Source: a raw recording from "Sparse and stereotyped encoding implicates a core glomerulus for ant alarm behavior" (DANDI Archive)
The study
The authors image odour-evoked calcium signals in the antennal lobe, the brain's first smell centre, of living clonal raider ants (Ooceraea biroi), to ask how alarm pheromones are represented across glomeruli and how alike this is between individuals.

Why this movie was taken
It is one of many recordings in the unilateral alarm pheromone series, in which ants received alarm pheromones or paraffin oil as control; it was not chosen for what it shows. A worker 98-104 days into adulthood expresses GCaMP6s in olfactory sensory neurons (ObirOrco-QF2, 15xQUAS-GCaMP6s; the line also carries ie1-DsRed). 12% 4-methyl-3-heptanone is given from 2.3 to 7.3 s. Right antennal lobe, two-photon; up is lateral, right anterior, though the picture may be rotated or mirrored. Left: fluorescence, brighter as calcium rises, dim planes brightened. Right: largest dF/F among planes against the first two volumes, black 0% or less to white +150%; falls are not shown. Maximum projection of 8 of 33 planes (35-140 µm deep, 15 µm apart), so depth is lost. 40 volumes, about 1.2 s apart, 0-47.18 s; 0.385 µm per pixel. Sideways shifts were corrected per plane; movement or depth drift can still cause speckle, patches or bright edges at right.

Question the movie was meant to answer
Does fluorescence in the antennal lobe change around the odour pulse, and if so where, when and for how long?

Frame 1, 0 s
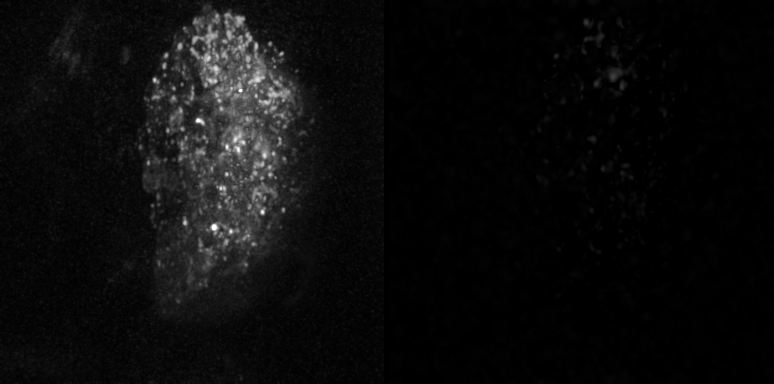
The antennal lobe is at rest, about 2.3 s before the alarm pheromone arrives. Olfactory sensory neurons in the antenna send axons into this lobe. In insects generally, each neuron expresses one main odorant receptor with the co-receptor Orco, and axons sharing a receptor converge on the same glomerulus. Clonal raider ants have roughly 500 glomeruli, so an odour's identity can be carried by which of these small units become active. There the axons synapse on projection neurons and local interneurons, which are unlabelled here.

GCaMP6s therefore reports calcium in the sensory axons and their terminals, the lobe's input. When spikes arrive, voltage-gated channels admit calcium and the indicator brightens; it decays slowly enough to outlast brief firing. The experiment asks whether 4-methyl-3-heptanone, a ketone alarm pheromone, recruits few or many glomeruli, and for how long.

Resting fluorescence already outlines the lobe, with many bright puncta that are probably axon swellings or terminals, overlaid from several depths. The dF/F map is nearly dark, with only a weak patch toward the lateral end. Because this volume is half of its own baseline, that patch means a slight difference between the first two volumes: perhaps spontaneous firing, or small movement, but not an odour response.

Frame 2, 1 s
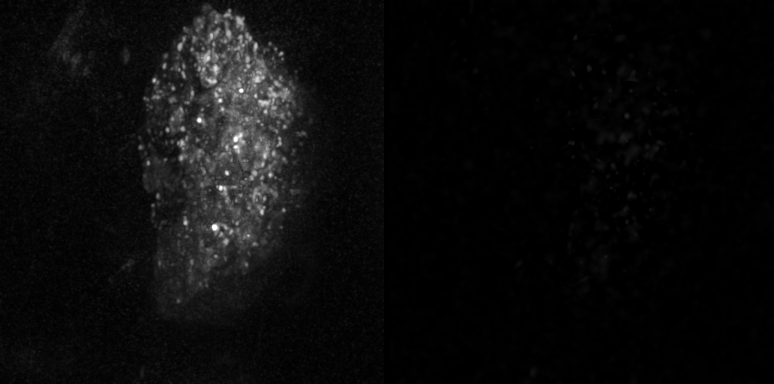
The lobe is still at rest, about a second before the pheromone, and no glomerulus has clearly switched on. The weak lateral patch has vanished and only faint speckle remains through the middle of the lobe. With a baseline averaged from just these two volumes, whatever sat above it in the first must sit below it in the second, so the exchange shows variation between volumes rather than one region quieting while another is recruited.

Many individual puncta have changed shape or sharpness while their neighbours hold position; one curved bright swelling, for example, now looks like a compact spot. That fits a small depth shift that brings different parts of the sensory axons into focus better than it fits calcium entry, which should brighten the terminals of a glomerulus together. Sparse spontaneous firing could still contribute. A pheromone response will have to be stronger, more glomerulus-shaped and longer-lasting than this resting flicker.

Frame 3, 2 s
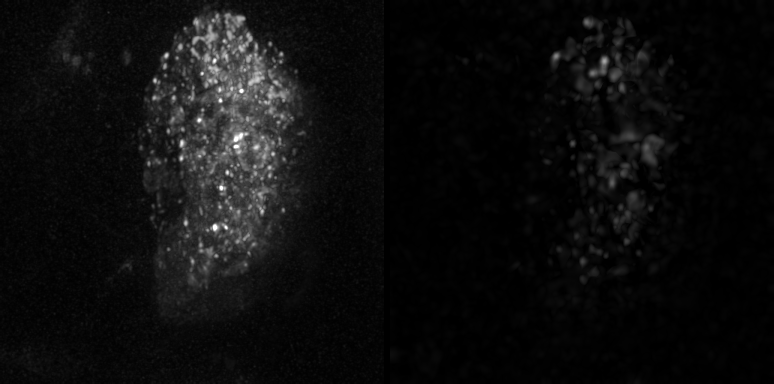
The pheromone pulse has only just begun, and the lobe already shows a sudden, lobe-wide change that comes too early and too diffusely to be convincing recruitment. Vapour must reach the antenna, bind receptors opened with Orco, and drive spikes before calcium rises in the terminals; GCaMP6s adds its own lag. In two other ants imaged the same way with a related alarm alcohol, the strongest glomeruli did not brighten clearly until about 6-8 s into the recording.

Here many small spots rise at once along the lobe, strongest near the lateral end, with a few broader patches on the anterior side of its middle. Those patches approach glomerular size. However, puncta change form more than between any other two successive volumes, while overall resting brightness rises only about 3%, so a small depth shift is the likelier explanation. A paraffin-oil control in another ant jumps by a similar amount in the same volume. This is also the first volume outside the baseline, so any drift shows more fully. Real input should grow from here in the same few glomeruli.

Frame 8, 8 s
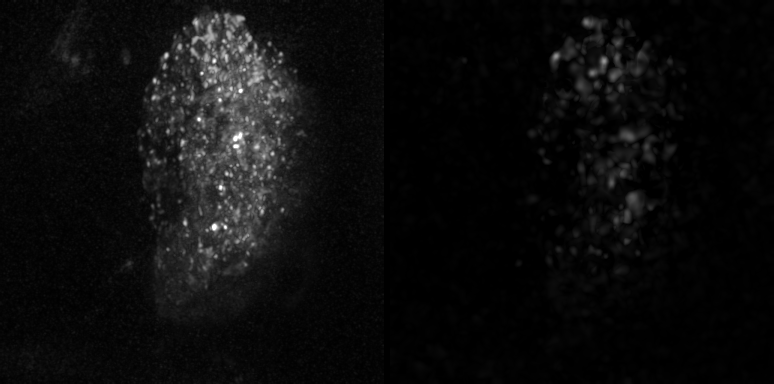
The antennal lobe has been through the whole pheromone pulse without any strong, clear recruitment of glomeruli. The pattern that appeared at 2 s, clustered at the lateral end and along the middle, largely persists through the odour and just past its end. Most of its spots were already near their full strength at the start of the pulse, whereas driven terminals should climb later: in two other ants given a related alarm alcohol, glomeruli began to brighten at about 6-8 s and the strongest exceeded 100% by 8-10 s. With puncta changing sharpness as well, a lasting depth shift probably explains most of the pattern here.

Two compact patches deserve watching because their timing is plausible. One in the middle of the lobe goes from about 30% to 39% at 7 s, and another farther medially from about 20% to 31% by 8 s, while the broad anterior patch beside them falls by more than half. They could be a few glomeruli receiving weak input, but the changes are small and opposite in neighbouring places, as drift would also produce. A sparse response would be expected: in younger workers, 48% of this ketone recruited medians of only two to four glomeruli (PMC11265976). Glomeruli between the sampled planes could be missed.

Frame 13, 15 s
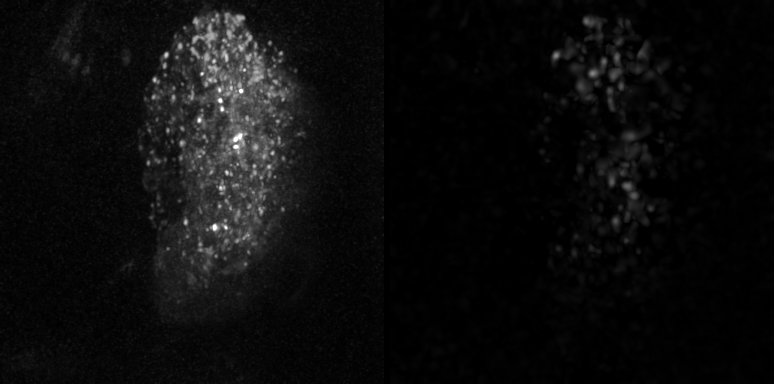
The antennal lobe has now had more than seven seconds without odour, yet no glomerulus has brightened strongly and the weak pattern has barely relaxed. Calcium clearance alone would not settle quickly: in two other ants given a related alarm alcohol, most driven glomeruli took until about 13-26 s to fall to half. What is missing here is the large rise that should come first. Most small spots at the lateral end keep their places, which supports lasting displacement, but one newcomer appears beside them: from about 12 s a short, narrow rod emerges, with brighter puncta in the resting image. It could be an axon segment gaining calcium or coming into focus.

The two compact patches remain ambiguous. Both hold through about 13 s with only small fluctuations. By 15 s the middle one is slightly dimmer, while the medial one loses its rounded form as two small spots appear beside it. A weak response followed by calcium clearance could explain this timing, but their rise of about ten percentage points is no larger than fluctuations in a paraffin-oil control. The abrupt replacement of a patch by neighbouring spots also fits a change of depth better.

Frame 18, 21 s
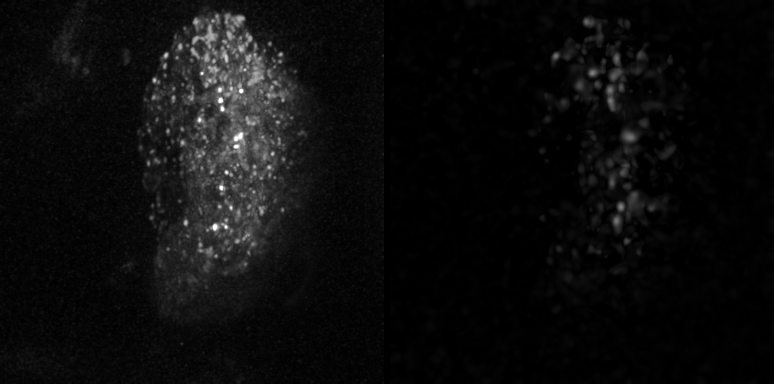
Nearly 14 s after the pulse, parts of the lobe are brightening rather than returning to rest, and its candidate glomeruli are not behaving like terminals clearing calcium after an odour. The narrow rod near the lateral end roughly doubles, from about 19% at 15 s to 38% at 21 s, with its puncta brightening in step in the resting image. One small spot beside the medial patch rises from about 10% to 35%. Each is only about 3 µm wide, more like axon swellings than whole glomeruli.

The medial patch regains a broader form by 16 s and is still present at 21 s, so its loss at 15 s was a fluctuation, not the end of a response. The middle patch, dim at 15 s, becomes rounder and brighter from about 17 s and reaches 44%, without a matching rise in its resting fluorescence.

Spontaneous firing could slowly load individual axons with calcium. Lingering pheromone is less likely, because it should weaken with time. Slow drift in depth, carrying particular swellings into focus while most of the lateral cluster stays put, remains at least as good an explanation. The case for a pheromone response is therefore weaker.

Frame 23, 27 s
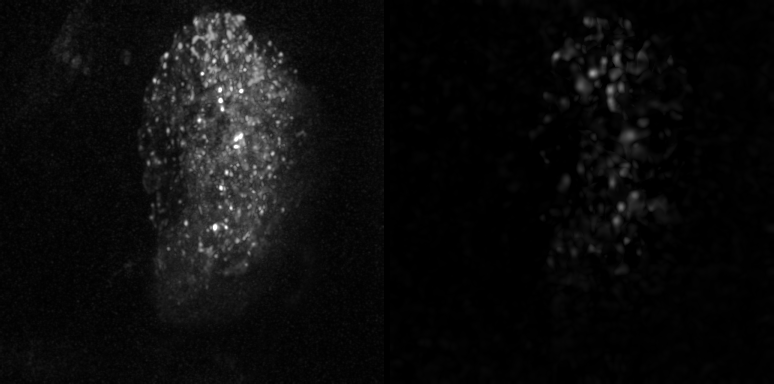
About 20 s after the pheromone ended, the lobe is still fluctuating around the same weak pattern, with no new glomerulus convincingly recruited. The middle patch, compact at 21 s, spreads into an elongated smear by 22 s, is dimmer at 23 s, then becomes rounder again by 25-27 s. The rise described at 21 s therefore now looks like one swing of a fluctuation rather than a steady late build-up.

Brief spontaneous bursts in one glomerulus's sensory axons could make it dim and recover over a few seconds. However, a glomerulus has fixed boundaries, so its terminals should brighten and fade within one outline; this patch changes outline, which fits small movements in depth better. The medial patch persists with minor changes in form, and the lateral rod has levelled off at about 32-40%. Driven glomeruli can stay bright for this long in other ants, so persistence alone does not exclude odour; the absence of a clear rise and decline does argue against it. At 27 s one small oval spot appears within a single volume on the posterior side, faint but previously absent, and could be a few axon swellings firing spontaneously.

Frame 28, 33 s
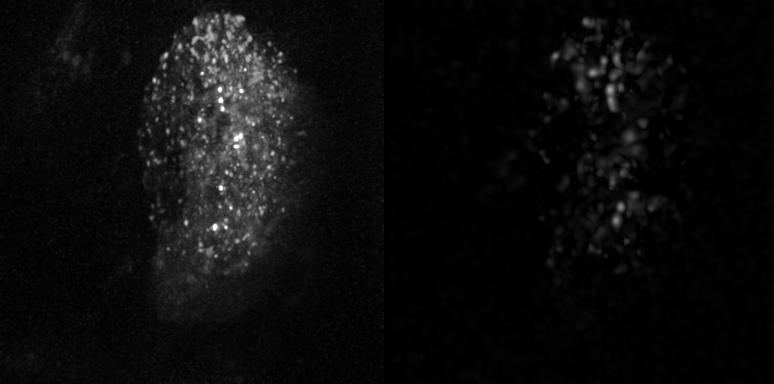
About 25 s after the pheromone ended, the lobe still shows no new glomerulus recruited and no return to rest; its clearest change is that the narrow lateral rod keeps brightening. It climbs from about 34% at 27 s to 47% at 33 s, and its row of puncta is brighter in the resting image too. At roughly 3 by 9 µm, such a shape is more like an axon segment or row of swellings than a whole glomerulus. A slow sustained calcium rise there is possible, but a gradual move into focus would look the same, and nothing ties it to the odour. The rest of the lateral cluster barely changes.

The middle patch is dim by 28-29 s, stretches across a wider strip at 30 s, shrinks at 31 s and is rounder again at 33 s, repeating its earlier swing in outline. The medial patch is fullest at 28 s, just as the middle one dims, then breaks down by 33 s while the two small spots beside it strengthen unevenly. Independent spontaneous firing in two glomeruli's sensory axons could make the patches vary out of step, but the shifting outlines still favour small depth movements. The posterior oval seen at 27 s fades to about half.

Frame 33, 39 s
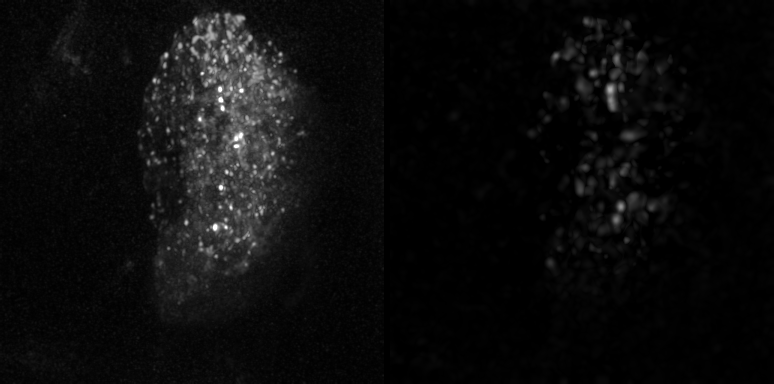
One small part of the lobe switches on abruptly, about 27 s after the pheromone ended. At 34 s two adjacent spots appear on the posterior side, between the middle and medial patches, where only a faint trace was present at 33 s. Each is only about 3-7 µm long, the size of axon swellings or part of a glomerulus. They do not fade alike: one drops by a third by 35 s and to under half by 39 s, while the other holds its level at 35 s and still keeps about three-quarters at 39 s. Neighbouring signals do not jump with them, which favours a local calcium rise, perhaps spontaneous spikes followed by slow clearance or continued low firing.

The unequal fading means they need not share one burst, and a local depth jolt cannot be excluded. So late and isolated a rise is unlikely to be driven by the odour: a paraffin-oil control also shows a single small spot switching on late and staying bright.

Elsewhere, the medial patch fills out again at 34 s and persists, the middle patch fluctuates as a faint elongated strip, and the lateral rod levels off near 50%, ending its long climb.

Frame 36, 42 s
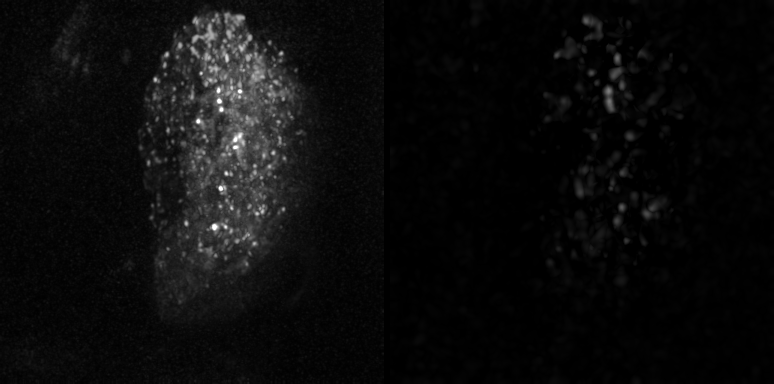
The lobe holds its weak pattern through 41 s, then changes in many places at once by 42 s, about 35 s after the pheromone ended. The broad medial patch almost vanishes within that one volume, the two small spots beside it dim, the middle patch shrinks to a faint dot, and most weaker patches fade too, so the mean rise across the lobe falls by more than a third. Calcium clearance after firing should dim each glomerulus gradually and on its own schedule. Here many separate places fall together while overall resting brightness does not change, and the puncta come to look more like their arrangement at the start of the recording. A small depth shift, partly back toward the original position, is therefore the likelier cause. A sudden, shared drop in spontaneous input remains possible.

The lateral rod joins in, losing about a third of its signal, which suggests that focus contributes to its brightness. On the posterior side, where two spots flared at 34 s, a faint elongated remnant still lingers eight seconds later, consistent with slow clearance, continued low firing, or a lasting offset. Nothing here resembles a delayed pheromone response.

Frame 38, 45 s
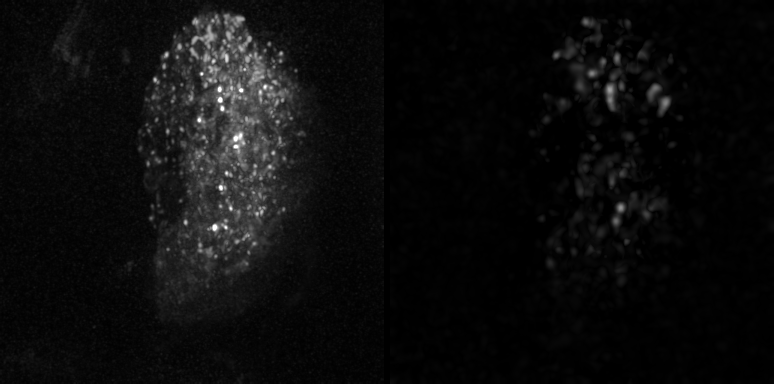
Two adjacent spots toward the anterior edge of the lobe's lateral half brighten abruptly, about 38 s after the pheromone ended. Only a faint streak marked the place at 42-44 s; by 45 s the pair is among the strongest signals in the lobe. A spontaneous burst could produce this, with spikes filling neighbouring sensory axons or terminals with calcium, but a local depth shift could also bring brighter swellings into focus.

That caution matters because the lobe is moving at the same time. Most spots that dimmed together at 42 s rise again by 45 s: the two small medial spots brighten, the lateral rod regains its earlier level, and the mean signal across the lobe returns close to its value at 41 s. Such a joint loss and recovery within about 2.5 s fits a brief displacement in depth followed by settling, rather than clearance and renewed firing everywhere. The anterior pair differs because it was almost dark before the displacement, so it is not merely regaining an old level. A patch anterior to the medial spots broadens at 44 s and fades by 45 s, the middle dot weakens further, and the posterior remnant stays faint. The delay makes odour drive unlikely for the pair.

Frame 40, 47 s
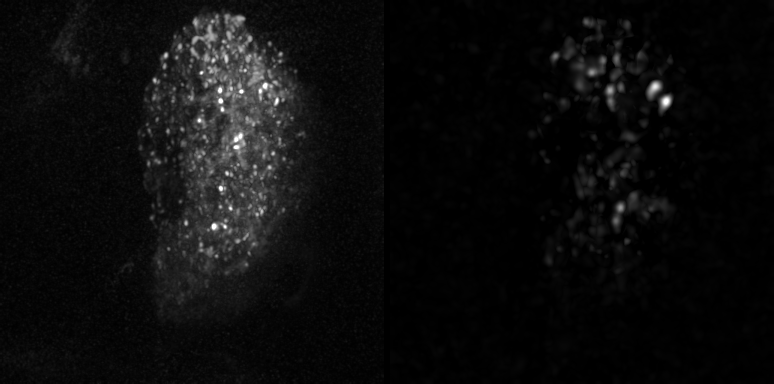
The pair of spots near the anterior edge of the lobe's lateral half keeps filling as the recording ends, about 40 s after the pheromone stopped. Both brighten steeply by 46 s and more slowly by 47 s, reaching roughly 140-150%, where the display begins to saturate. Their centres stay within about 1 µm, resting fluorescence shows brighter swellings there, and surrounding signals barely change. This is the movie's best candidate for real sensory input: continued firing, with calcium entering faster than it is cleared and GCaMP6s summing successive spikes. The climb over three volumes fits sustained firing better than a single brief burst. Each spot is only about 3-5 µm across, whereas the strongest odour-driven glomeruli in two other ants were roughly 11-14 µm, so these are probably a few axon swellings or part of a glomerulus. Slow local drift could still contribute, and no decay is recorded to settle it.

Elsewhere the lateral rod dims somewhat and the medial spots change little. The lobe's strongest rise is therefore late and probably spontaneous, whereas the pulse evoked no clear response in the sampled planes; the same planes showed glomeruli rising above 100% in two ants given a related alarm alcohol. A weak or unsampled response remains possible.

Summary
Odorant receptors paired with Orco drive spikes in antennal sensory neurons, whose axons end in glomeruli. Calcium entering the terminals brightens GCaMP6s, so this movie reports input to the lobe, not the output of its unlabelled projection neurons.

At rest (0-1 s) the axons show many bright puncta and only faint flicker. A scattered dF/F pattern appears in one step at 2 s, as the pheromone begins, and persists through the pulse and long after it. A paraffin-oil control in another ant makes a similar step, so small movement in depth probably explains much of this. Patches in the middle and medial lobe fluctuate and change outline without an orderly rise and decay. A narrow rod near the lateral end emerges from about 12 s and climbs to about 50% by 34 s. Two posterior spots flare abruptly at 34 s, then fade slowly and unequally. Most signals dip together at 42 s and recover by 45 s, as a passing depth shift would produce. From 45 to 47 s, two neighbouring spots near the anterior edge of the lateral half brighten strongly in place, probably through spontaneous firing in their sensory axons.

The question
The sampled planes show no clear odour-evoked response. Fluorescence differs from baseline during the pulse, but the change is already complete at odour onset in most places, before a driven response should have developed. In two other ants given a related alarm alcohol, glomeruli began to brighten at about 6-8 s, rose above 100%, and mostly fell to half between 13 and 26 s. Here no place rises by more than about ten percentage points between the early pulse and that window, no more than in the paraffin-oil control. The middle and medial patches, slightly stronger from 7 to 13 s, are the only candidates for a weak response, and they cannot be separated from drift. The clearest rise, at 45-47 s, comes about 38 s after the odour and is unlikely to be evoked by it. A weak, brief or unsampled response remains possible, because the baseline is two volumes, most planes are not shown, and in younger workers this ketone recruits only a few of about 500 glomeruli even at higher concentration (PMC11265976).

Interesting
1. Two adjacent spots brighten together at 45-47 s. Each is 3-5 µm across, so they are probably axon swellings or parts of one glomerulus sharing spontaneous input. I am moderately confident that this is calcium, less so because the lobe had just shifted. Longer recordings without odour, viewed plane by plane beside the non-calcium DsRed signal if it labels this tissue, would separate firing from movement; silencing antennal spikes should abolish firing.

2. Two posterior spots rise within one volume at 34 s, fade at different rates and leave a remnant at 42 s. This could be local firing with slow clearance, or a jolt in depth. My confidence in firing is low to moderate; a paraffin-oil control also shows a small spot switching on late, so odour is not needed. Faster single-plane imaging would show whether the two share calcium kinetics.

3. The lateral rod brightens over some 20 s, then loses a third of its signal at 42 s and regains it. It looks like a row of axon swellings, either gaining calcium or drifting into focus; the shared dip shows that focus probably contributes. Confidence is moderate for swellings, low for calcium. Staining for presynaptic proteins and ratiometric calcium imaging would help tell them apart.

